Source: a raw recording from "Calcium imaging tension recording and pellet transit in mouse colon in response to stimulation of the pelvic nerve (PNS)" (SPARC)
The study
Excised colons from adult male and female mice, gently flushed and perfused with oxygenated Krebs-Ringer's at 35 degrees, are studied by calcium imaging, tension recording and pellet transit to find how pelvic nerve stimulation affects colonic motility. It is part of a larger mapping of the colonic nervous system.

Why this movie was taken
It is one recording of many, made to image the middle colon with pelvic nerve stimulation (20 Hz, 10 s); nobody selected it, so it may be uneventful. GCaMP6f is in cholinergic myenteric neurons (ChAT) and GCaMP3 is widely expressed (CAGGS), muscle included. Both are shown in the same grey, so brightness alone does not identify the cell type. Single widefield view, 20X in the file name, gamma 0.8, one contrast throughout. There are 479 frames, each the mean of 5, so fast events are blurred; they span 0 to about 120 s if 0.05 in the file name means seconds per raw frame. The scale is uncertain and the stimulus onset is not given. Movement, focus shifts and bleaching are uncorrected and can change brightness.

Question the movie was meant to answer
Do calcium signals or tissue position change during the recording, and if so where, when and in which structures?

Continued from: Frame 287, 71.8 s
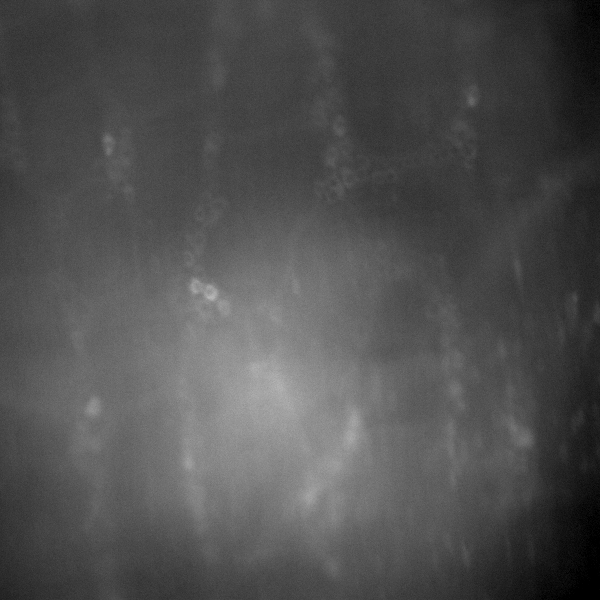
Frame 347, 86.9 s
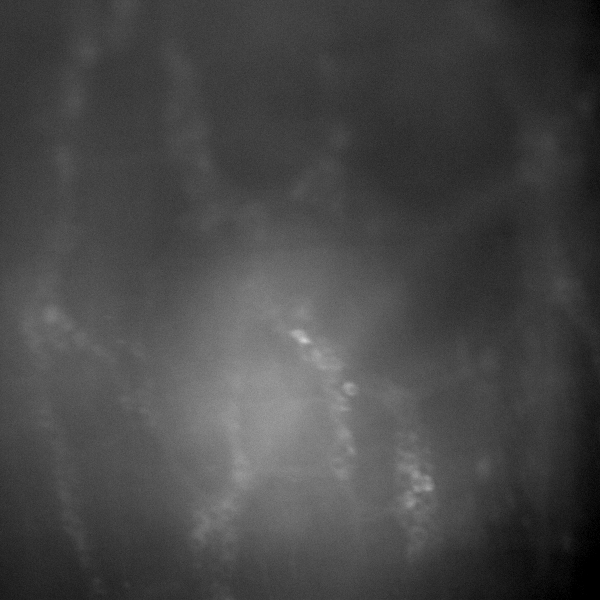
The circular muscle stays on its roughly 5-s rhythm, with spindle-shaped cells bright at 74.3 and 79.3 s and broad blurred streaks at 84.4 s, separated by quiet samples. The 79.3 s episode is a strong focus control: the bright mid-field neurons are crisp rings, as at 76.8 s, while the muscle beside them glows strongly though out of focus. A muscle calcium rise therefore fits better than refocusing onto muscle.

The plexus stays nearly still until 81.8 s, then slides back leftward across its ganglia by about a quarter of the field, reversing the earlier rightward drift. The bright pair and upper chains move together, so neighbouring colon probably pulls this patch. The slide spans one muscle episode, but earlier episodes caused no such displacement.

A ganglion from the right now lies centrally. One neuron outshines neighbours it resembled at 84.4 s, a tentative transient, since movement smears it and focus and illumination changed. Pelvic-nerve drive remains unproven.

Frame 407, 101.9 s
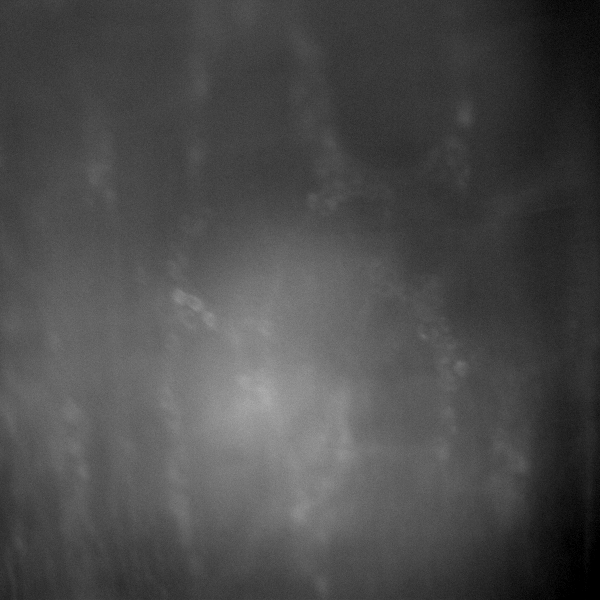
The circular muscle stays on its roughly 5-s rhythm, and its activity travels from left to right while the colon makes another large excursion. Spindle-shaped cells are streaky and blurred centrally at 89.4 s and dense and sharp toward the right at 94.4 s. At 96.6-97.1 s a fine mesh lights up only at the left; it fills the middle by 98 s and reaches the right by 99.4-99.9 s as the left clears. Steady order over some 3 s, with the front passing neurons that barely shift focus at first, makes a propagating calcium wave likelier than refocusing. Few cells are visible at 91.9 and 101.9 s.

The plexus slides rightward across its ganglia by about a third of the field, fastest before 91.9 s, then returns partway by 99.4 s and nearly stops. The bright pair moves farther than the right-hand ganglia, narrowing their spacing; longitudinal shortening or wall tilt could contribute to pull from neighbouring colon.

The bright neuron at 86.9 s no longer stands out at 89.4 s, although its ganglion's rings sharpen. That modestly strengthens the transient interpretation, but movement through uneven illumination remains a caveat.

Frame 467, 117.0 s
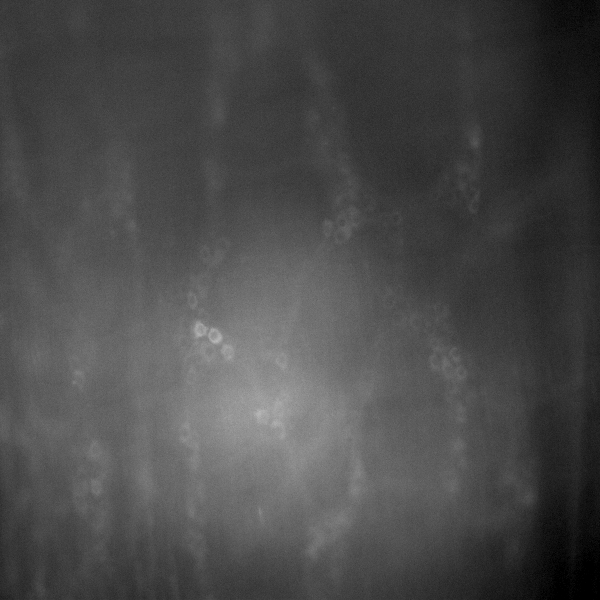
The circular muscle keeps its roughly 5-s rhythm: activity peaks on the left at about 102.6, 107.6 and 112.4 s and at the lower right some 2 s later, with few cells lit between. A left-to-right wave therefore explains why cells shine mainly at the lower right at 104.4, 109.5 and 114.5 s while faint streaks mark the left at 106.9 and 112.0 s. A rhythm that spans almost two minutes outlives a 10-s nerve train, so a pacemaker is its likelier source; in this preparation interstitial cells of Cajal raise calcium at a similar rate (PMC11937701).

The colon is settling. The plexus shifts leftward, then rightward across its ganglia by about an eighth of the field until 109.5 s. From 112.0 to 117.0 s it moves little across them, although muscle lights up at 114.5 s.

One neuron at the edge of an upper ganglion probably fires. It brightens at about 104.9 s, outshines every neighbour at 105.6 s and fades by about 107 s while the rings around it stay in similar focus.

The bright row's three neurons end as rings with dark nuclei, so strong sensor expression fits better than damage. Their middle cell dims and blurs at 114.5 s, then resharpens: refocusing, not firing.

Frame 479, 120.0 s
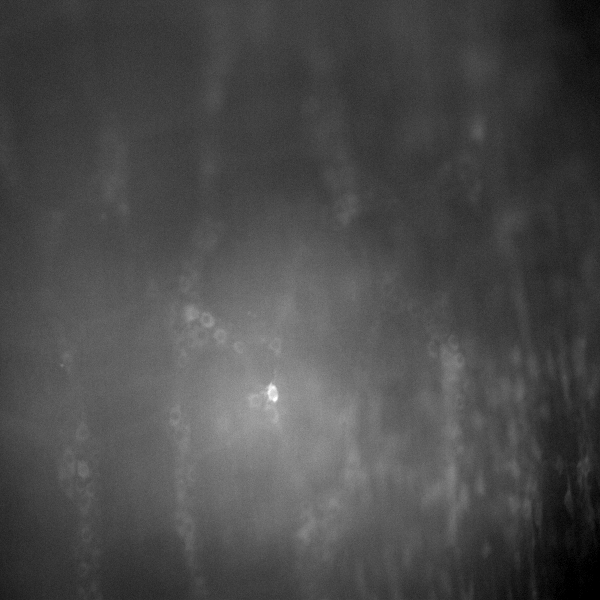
A single myenteric neuron probably fires, giving the clearest isolated neuronal transient of the recording. In the small mid-field cluster it is a ring about as bright as its neighbours at 118.5 s, near saturation by 119.0 s, and still bright at 120.0 s. Adjacent neurons stay in similar focus without brightening, so refocusing or uneven illumination cannot easily explain it. A short process shows above the cell body, as expected for cytosolic GCaMP. Its decay is not recorded, so injury-related calcium loading remains possible.

The circular muscle's next episode, again about 5 s after the last, spreads clearly from left to right: streaks on the left at 117.5 s, in the middle at 118.0-118.5 s and on the right from 119.0 s, as the left clears. The plexus moves along its ganglia by about 2% of the field, upper and lower parts almost alike, consistent with circular shortening that carries this patch along. The neuron lights as activity passes, so contraction might excite it mechanically, or the timing may be coincidental. If the train came at 30-40 s, as in the published protocol (PMC11937701), direct pelvic drive this late is unlikely.

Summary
The myenteric plexus lies between two muscle layers; its neurons can excite or relax them, while pacemaker cells can drive muscle rhythm without nerve input. Here probable circular muscle, perhaps with interstitial cells, raised its calcium about every 5.2 s from start to end, including a blurred episode at 13 s. Activity usually began and cleared left-first. It took about 0.5-0.75 s to cross much of the field before 32 s and about 1.5-2 s after 60 s.

A large contraction was superimposed from 33 to about 57 s. The plexus slid leftward by over two-fifths of the field by 36 s and held, swept rightward from 39.9 to 44.5 s, then back left until about 52 s. Glow rose and beat at roughly 1.5-2 Hz. Neurons throughout the visible ganglia brightened, selectively at 38.4 s and most strongly at 44.4-44.9 s. The beat and glow faded by about 57-59 s, and the colon returned toward its starting place by 65 s. Further excursions came at 83-97 s. Single neurons brightened at 10.8-15, 13-18, 104.9-107 and 118.5-120.0 s.

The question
Yes, both changed. Tissue position changed most at 33-52 s, with a slow return at 59-65 s and a second excursion at 83-97 s. Calcium very probably changed in circular muscle, best shown at 69.3-71.8 and 76.8-79.3 s when nearby neurons stayed sharp, and in neurons across the ganglia at 38-47 s, when sharp cells had about four times their earlier contrast. The 1.5-2 Hz beat, including the 49.2 s flash, is probably muscle calcium: neuron outlines did not follow it, as they would a lamp. Focus and uneven illumination still affect many other brightness changes. The stimulus is not marked in the movie. The published protocol for this preparation puts it 30 s into the recording (PMC11937701), and another pelvic-nerve recording in this dataset, in nitrergic neurons, also shifts leftward from about 31 s. On that timing the contraction starts about 3 s into the train and the pelvic nerve is its likely trigger, but there is no unstimulated control to exclude a spontaneous one.

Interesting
1. The 33-57 s event resembles a neurogenic contraction: large displacement, sustained muscle glow, a beat near 2 Hz and widespread cholinergic recruitment. In other work neurons oscillate at about 1.9 Hz during such contractions, spontaneous or pelvic-evoked (PMC11937701). I am confident of the contraction and neuronal brightening, and fairly confident of the beat's muscle origin. The full 20-Hz frames, time-stamped stimulation, sham trials and hexamethonium would test it.

2. Probable circular muscle cycled about every 5 s before, during and after the contraction, and its left-to-right spread was slower afterwards. Interstitial-cell pacing is the likely source, and lasting changes in excitability or coupling could slow the wave, though changed wall shape or focus could mimic this. The rhythm and direction are well supported; the cause is a guess. Motion-corrected imaging with tetrodotoxin, then ANO1 or L-type calcium-channel block, would test it.

3. Single neurons brightened outside the contraction while their neighbours did not, one of them as a muscle wave passed. They could be spontaneously active, mechanosensitive or synaptically driven. A calcium rise is likely; its cause is unknown. Longer recording, controlled stretch with muscle paralysed, and hexamethonium would separate these.

